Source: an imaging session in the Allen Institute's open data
# Fast motion turns down most inhibitory neurons in upper visual cortex, and nineteen deeper cells go the other way

A stronger stimulus might be expected to recruit more inhibitory neurons. In this mouse's primary visual cortex it recruited fewer. A faint grating excited 78% of the interneurons imaged. A high-contrast grating moving fast suppressed 84% of them, mostly the same cells. The typical interneuron was far less active during fast motion than in front of the blank screen midway through the session.

Nineteen cells clearly went against the trend. All lay in the deeper half of the imaged tissue, and they brightened while their neighbours dimmed. They look like a source of the suppression, but their behaviour from trial to trial leaves that question open.

## The circuit and the experiment

Cortical interneurons release GABA and fall into a few families. Parvalbumin (PV) cells inhibit the cell bodies of excitatory pyramidal neurons. Somatostatin (SST) cells inhibit pyramidal dendrites and also most other interneurons. VIP cells mainly inhibit SST cells, and neurogliaform cells, common in layer 1, spread a slow inhibition around them. Because the families inhibit one another, a stimulus that drives one can silence another.

Here all families carried the calcium indicator jGCaMP8s, so they were seen together but cannot be told apart by any label. The Allen Institute imaged eight planes, 48 to 306 µm deep, running from layer 1 to about the bottom of layer 2/3. Each was 400 µm wide and was sampled about 11 times a second. They held 556 interneurons once likely duplicates between planes were removed.

The mouse, a male of about 20 weeks, had no task and was free to run on a disc. Over an hour it saw 1,093 drifting gratings in eight directions, each for 2 s with 1 s of grey between. Two blocks varied contrast from 5 to 80% at a drift rate of 1 Hz. Each was followed by a block that varied drift rate from 1 to 15 Hz at 80% contrast. Six minutes of grey screen divided the session. "Fast" below means 8 or 15 Hz, which at the one stripe width used is 200 or 375 degrees of visual angle per second.

The stored stimulus times ran 20 s early and were corrected. Grating identities were inferred from numbered conditions and checked against the cells' responses. Activity is given as ΔF/F, the percentage by which a cell's fluorescence exceeds its baseline, after a standard correction removes about four fifths of the background glow from surrounding axons and dendrites. A response is the change from the half second before a grating.

## Most interneurons reverse sign between faint and fast gratings

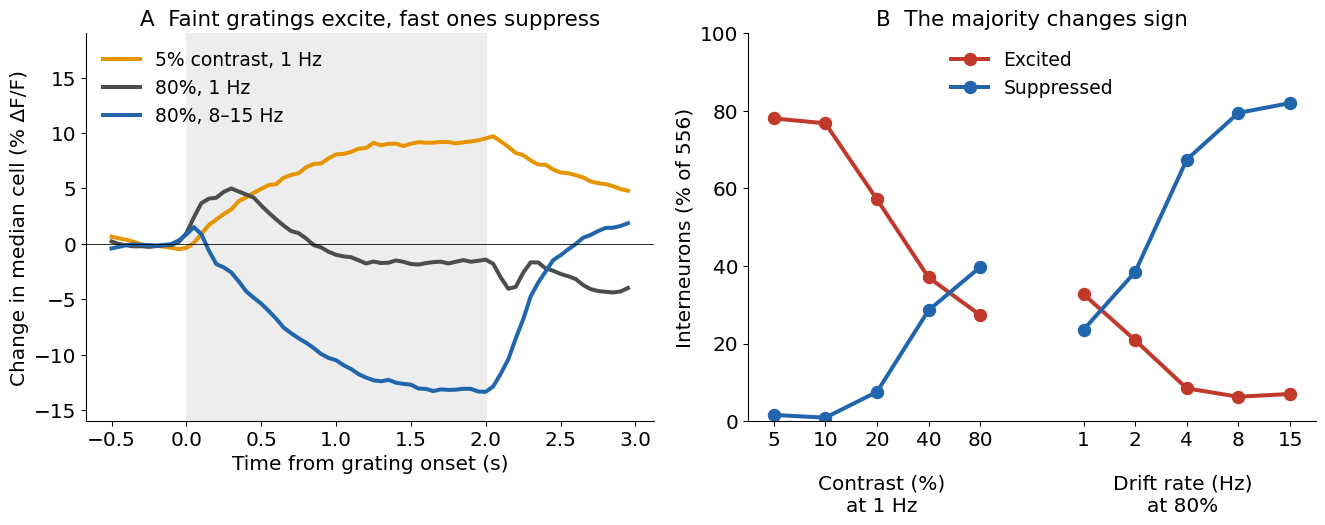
At 5% contrast, 434 cells were excited and only 9 were suppressed. The median cell rose slowly, over about a second, for an average gain of 8%. A slow grating at 80% contrast produced a brief burst that was gone within a second, and it split the population: 27 to 33% of cells were excited and 24 to 40% suppressed, depending on the block.

Speed settled the matter. The suppressed share reached 67% at 4 Hz, 79% at 8 Hz and 82% at 15 Hz. Across all fast gratings 467 cells were suppressed, and the median cell fell by 11%. The fall was half complete in 0.6 s and half undone 0.3 s after the grating ended. It involved 97% of cells in the shallowest plane and 66% in the deepest.

Individual cells changed sign. In all, 384 were both excited by the faintest grating and suppressed by fast ones. Of the 182 excited by the strong 1 Hz grating, 128 were suppressed when it moved fast.

Locomotion does not explain this, since 484 cells were suppressed in trials when the mouse was still and 361 in the fewer trials when it ran. The faintest grating raised the median cell by 6% at rest and 10% during running. Nor does the background glow explain it: with that subtracted in full, 436 cells remained suppressed, and about 60% were still excited by the faintest grating. When a grating was omitted from the drift-rate blocks, activity rose instead of falling. The fast gratings were also still reaching the cortex. Their direction could be read from the population on 57% of held-out trials, against 12.5% by chance and 89% at 1 to 2 Hz.

Part of this is known. VIP cells respond to faint gratings and are suppressed by strong ones, while SST cells prefer strong ones (Millman et al., 2020, eLife). At 2 Hz, gratings also suppress some neurogliaform cells and the small Sncg family, whereas PV and SST cells that respond are almost always excited (Bugeon et al., 2022, Nature). The surprise is the breadth at higher speeds, since 84% is too large a share to be VIP cells alone. A reasonable guess is that fast, large gratings shut down much of the local excitatory network, so that interneurons of several families lose their drive together. Pyramidal cells were not recorded, so this remains untested.

## Nineteen deeper cells hold out

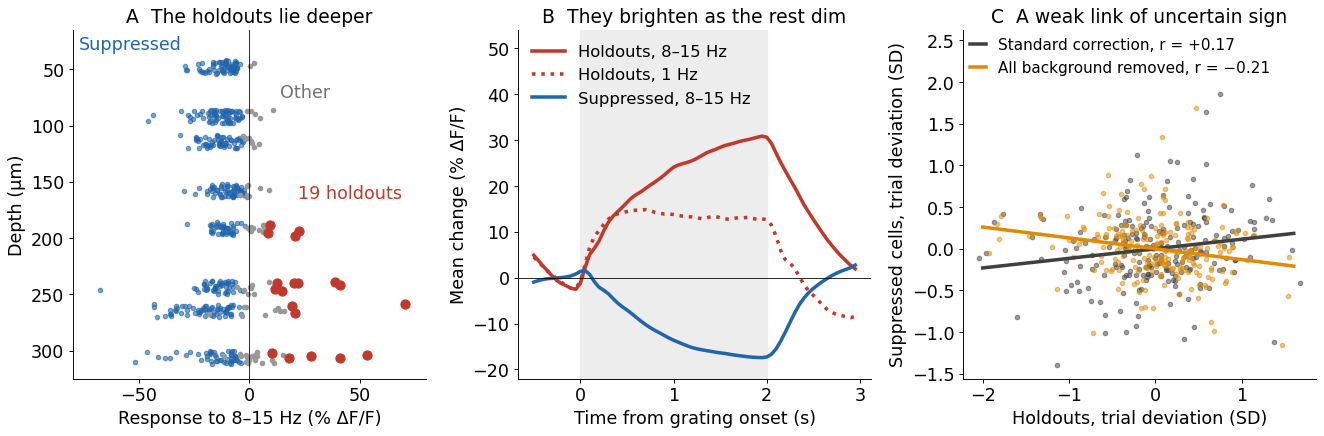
Nineteen cells, the holdouts, brightened during fast gratings even before any correction for the dimming background. Another 22, four of them in the upper planes, rose only after that correction and are less certain. The holdouts all lay at 192 µm or deeper. They made up 7% of the 277 cells there and none of the 279 cells above. They were scattered, no two closer than 29 µm sideways, so they are not a few cells seen twice. Every cell picked out this way in one half of the session was excited again in the other half.

As a group, the holdouts mirrored the majority. They were nearly at baseline on the grey screen, and their mean response grew with contrast, from 5% for the faintest grating to 25% for the strongest. Their time course depended on speed. In the drift-rate blocks, 1 Hz gratings brought them to a plateau of about 14% within half a second. During fast gratings they reached 16% by then and kept climbing, to 30% in the last half second. All 19 showed this climb, and 17 showed it in uncorrected fluorescence.

The climb need not mean accelerating firing. The holdouts' calcium signal took about 0.6 s to decay, so steady firing would make it build up in this way. Firing inferred from the signal held roughly level during fast gratings, but halved within about a second at 1 Hz. The holdouts thus seem to adapt to slow motion and keep responding to fast motion.

A preference for high contrast and large stimuli is typical of SST cells (Millman et al., 2020; Bugeon et al., 2022). The best guess is that the holdouts are a subset of SST cells, though their identity was not measured. They are not simply the cells that like contrast. Of 91 cells preferring high contrast, only 16 were holdouts, and 39 were suppressed by fast motion.

## The holdouts act together, but their link to the suppression is unclear

If the holdouts silenced the others, a trial on which they responded unusually strongly should bring unusually deep suppression. Across 216 fast gratings, with the stimulus and running accounted for, the link was weak and its sign depended on the background glow that both groups share. Their responses were positively correlated with the standard correction (r = +0.17) and negatively with the background removed in full (r = −0.21), which may overcorrect. Their activity levels in the still mouse were also weakly opposed (r = −0.25).

The holdouts are unlikely to be the whole explanation. Strong 1 Hz gratings in the contrast blocks raised them about as much as fast ones did, yet lowered the median cell by less than 3%.

The holdouts did fluctuate with one another. Pairs of them had a mean trial-to-trial correlation of 0.41, compared with 0.20 for pairs of suppressed cells and 0.05 for mixed pairs. Such coupling was not unique to them, as the 19 most reliably suppressed cells reached 0.40. What stands out is that the two groups each varied together, yet largely independently of the other. They may draw on different inputs, the holdouts perhaps on deeper excitatory cells that keep following fast motion.

## Horizontal and vertical gratings drive the population more than diagonals

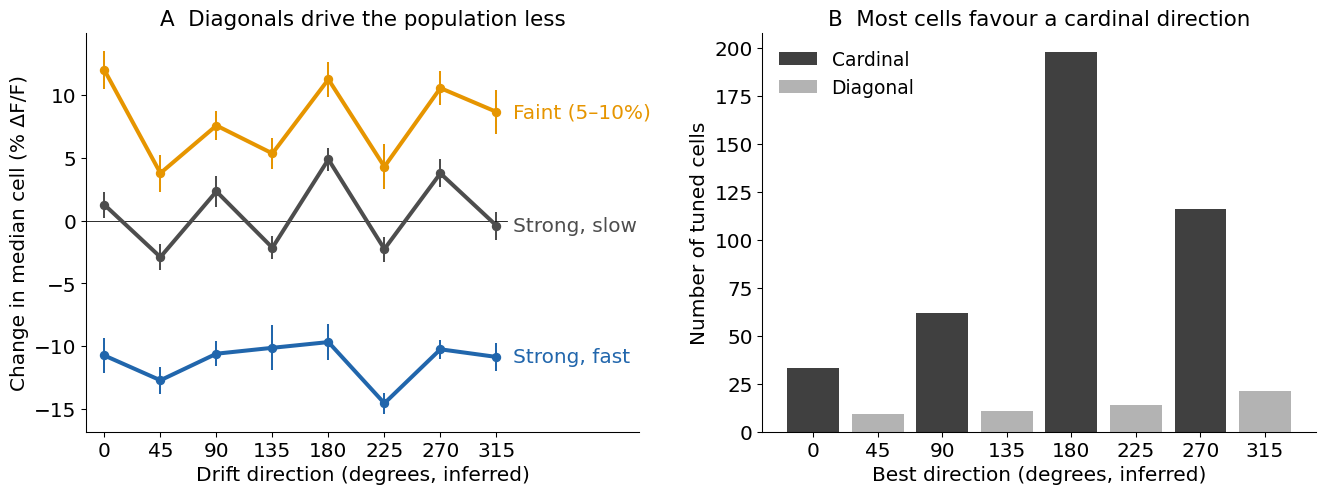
The population's response zigzagged around the compass. For strong, slow gratings (20 to 80% contrast, 1 to 2 Hz), the median cell rose by 3% for the four cardinal directions and fell by 2% for the four diagonals. In all, 357 cells significantly favoured cardinals and only 19 favoured diagonals. Of 464 cells whose response depended on direction, 88% did best at a cardinal one, or 83% with the background removed in full. About two in five did best at 180 degrees, which is back-to-front motion.

The bias was present at every depth, in both halves of the session, and both during running and at rest. None of 1,000 shuffles of the directions matched it. It was already present at 5% contrast and vanished only at 15 Hz. The holdouts as a group did not share it for slow gratings.

Mouse visual cortex is known to over-represent cardinal orientations. Interneurons that pool many local excitatory cells would average away those cells' individual preferences and keep the bias they have in common. That could turn a modest excess among pyramidal cells into a widespread preference among interneurons.

One expected bias was missing. VIP cells strongly prefer faint front-to-back motion, here 0 degrees (Millman et al., 2020). At low contrast this mixed population responded about equally to that direction and its opposite, by 12% and 11%. The excitation by faint gratings is thus probably more than a VIP response. All the angles rest on the inferred order of conditions, although the alternation itself does not.

## A blank screen releases the cells from strong gratings

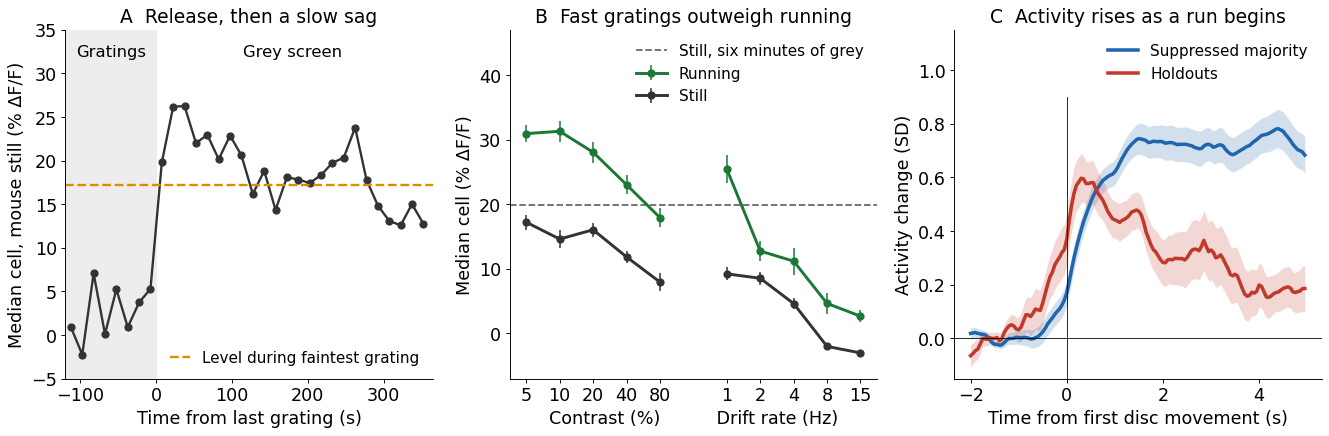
When the first drift-rate block gave way to grey, the interneurons were released. With the mouse still, the median cell had averaged 3% over the last two minutes of gratings. It reached 18% within 3 s and peaked at 27% after 15 to 30 s. It then sagged to 14% in the last minute, averaging 20% over the whole six. The holdouts went the other way, from 21% to 2%.

In the still mouse, the faintest grating held the median cell at 17%, within the range it passed through on grey. Fast gratings pushed it to −3%, just below its estimated baseline. The excitation by faint gratings is nonetheless more than a recovery from the preceding stimulus. Omitted gratings in the contrast blocks brought no rise, and 310 cells were still excited when one grating of 5 to 10% contrast followed another.

Many of these cells can evidently stay active for minutes without any pattern to look at, and fast gratings take that activity away. Ongoing local excitation could sustain it. The high level may not be their usual resting state, however. It followed 14 minutes of strong gratings and faded as a long rebound would. In the 20 s of grey before the very first grating the median cell sat at only about 5%, although the baseline is least certain that early.

## Contrast leaves a calcium trace for seconds, but the pattern lasts the hour

The 358 cells that preferred low contrast carried a trace of the previous grating. In the gap after a faint one they averaged 30%, and after a strong one 17%. The difference survived through the next grating (28% against 22%) and into the gap after it. By about 7 s it was gone. Repeating an orientation made no detectable difference. Slow clearance of calcium could explain the whole trace. It faded smoothly, with a time constant of about 2 s, and firing inferred from the signal no longer differed during the next grating.

The holdouts may have adjusted to the broader context. In the still mouse, an identical strong 1 Hz grating brought them to 24% when it appeared among mostly weaker gratings, but to 18% when every grating was strong. Sixteen of the 19 shifted this way. The all-strong blocks came later, however, and the holdouts faded through the session. Allowing for that leaves a gap of 3 to 4 points, which could reflect an input that adapts to the prevailing contrast.

The suppression did not habituate. Fast gratings lowered the median cell by 10% in the first half of the session and by 12% in the second, and cells kept their relative responses (r = 0.93). The holdouts' response shrank from 29% to 21%. The focal planes drifted by roughly 7 to 10 µm over the hour, so that decline need not be biological.

## Interneurons stir just before a run, but fast motion outweighs running

The mouse ran for 29% of the session, typically at 45 cm/s. For the same stimuli, running raised activity in 67% of cells and lowered it in about 10%. The cells it lowered were commonest in the top and bottom planes, about a fifth of each, against 6% in between. Running is known to activate VIP, SST and PV cells alike during visual stimulation (Pakan et al., 2016, eLife).

The effect was largest for the slowest gratings. Running added 10 to 16 percentage points to the median cell at 1 Hz, whatever the contrast, but only 4 to 7 at every rate from 2 to 15 Hz. In a running mouse watching fast gratings the median cell sat at 4%, far below its 20% in a resting mouse during the long grey period. Fast gratings may push many cells so far below threshold that the extra drive of locomotion yields few spikes. That would not explain the drop at 2 Hz, where the cells were still well above baseline.

Activity also led movement. In about two thirds of starts from rest, the population rose in the last half second before the disc first moved. The rise was small, about a tenth of a cell's standard deviation, but exceeded that at other equally still moments (p = 0.002). It was about twice as large in the deeper four planes as in the upper four. An arousal signal such as acetylcholine, or input from motor cortex, could explain it. So could a shift of posture too small to turn the disc.

The two groups then parted. The holdouts peaked about 0.5 s into the run and fell to a third of that peak by 3 to 5 s, although much of the peak was shared with the background glow. The majority levelled off within 2 s and stayed high. So the holdouts respond mainly to the start of a run, while the majority report that it is continuing.

## Almost no interneuron ignored the screen

Only 3 of the 556 cells showed no reliable response to anything shown, or about 11 with the background removed in full. Of the three, two lay at the very edge of the image and had signals that looked like movement artefacts, and the third was dim. There was no convincing class of visually indifferent interneurons, although cells that never fired may have gone undetected. This near-total involvement fits the dense local connections that interneurons are known to receive: when the network shifts, nearly all of them shift with it. A survey that used only strong, fast gratings and counted only increases would have called more than nine in ten of these cells unresponsive.

## What one session can say

These results come from one patch of cortex in one mouse. Calcium is a slow, indirect measure of firing, and pupil size and eye position were not available. The reversal of sign, the holdouts and the bias between alternating directions each repeated across the two halves of the session. The cell identities and mechanisms are proposals. Fewer active interneurons also need not mean less inhibition onto every target, since a few SST cells can reach many dendrites. What fast motion clearly changed was which interneurons were active: hundreds across the upper layers gave way to a small group lying deep among them.

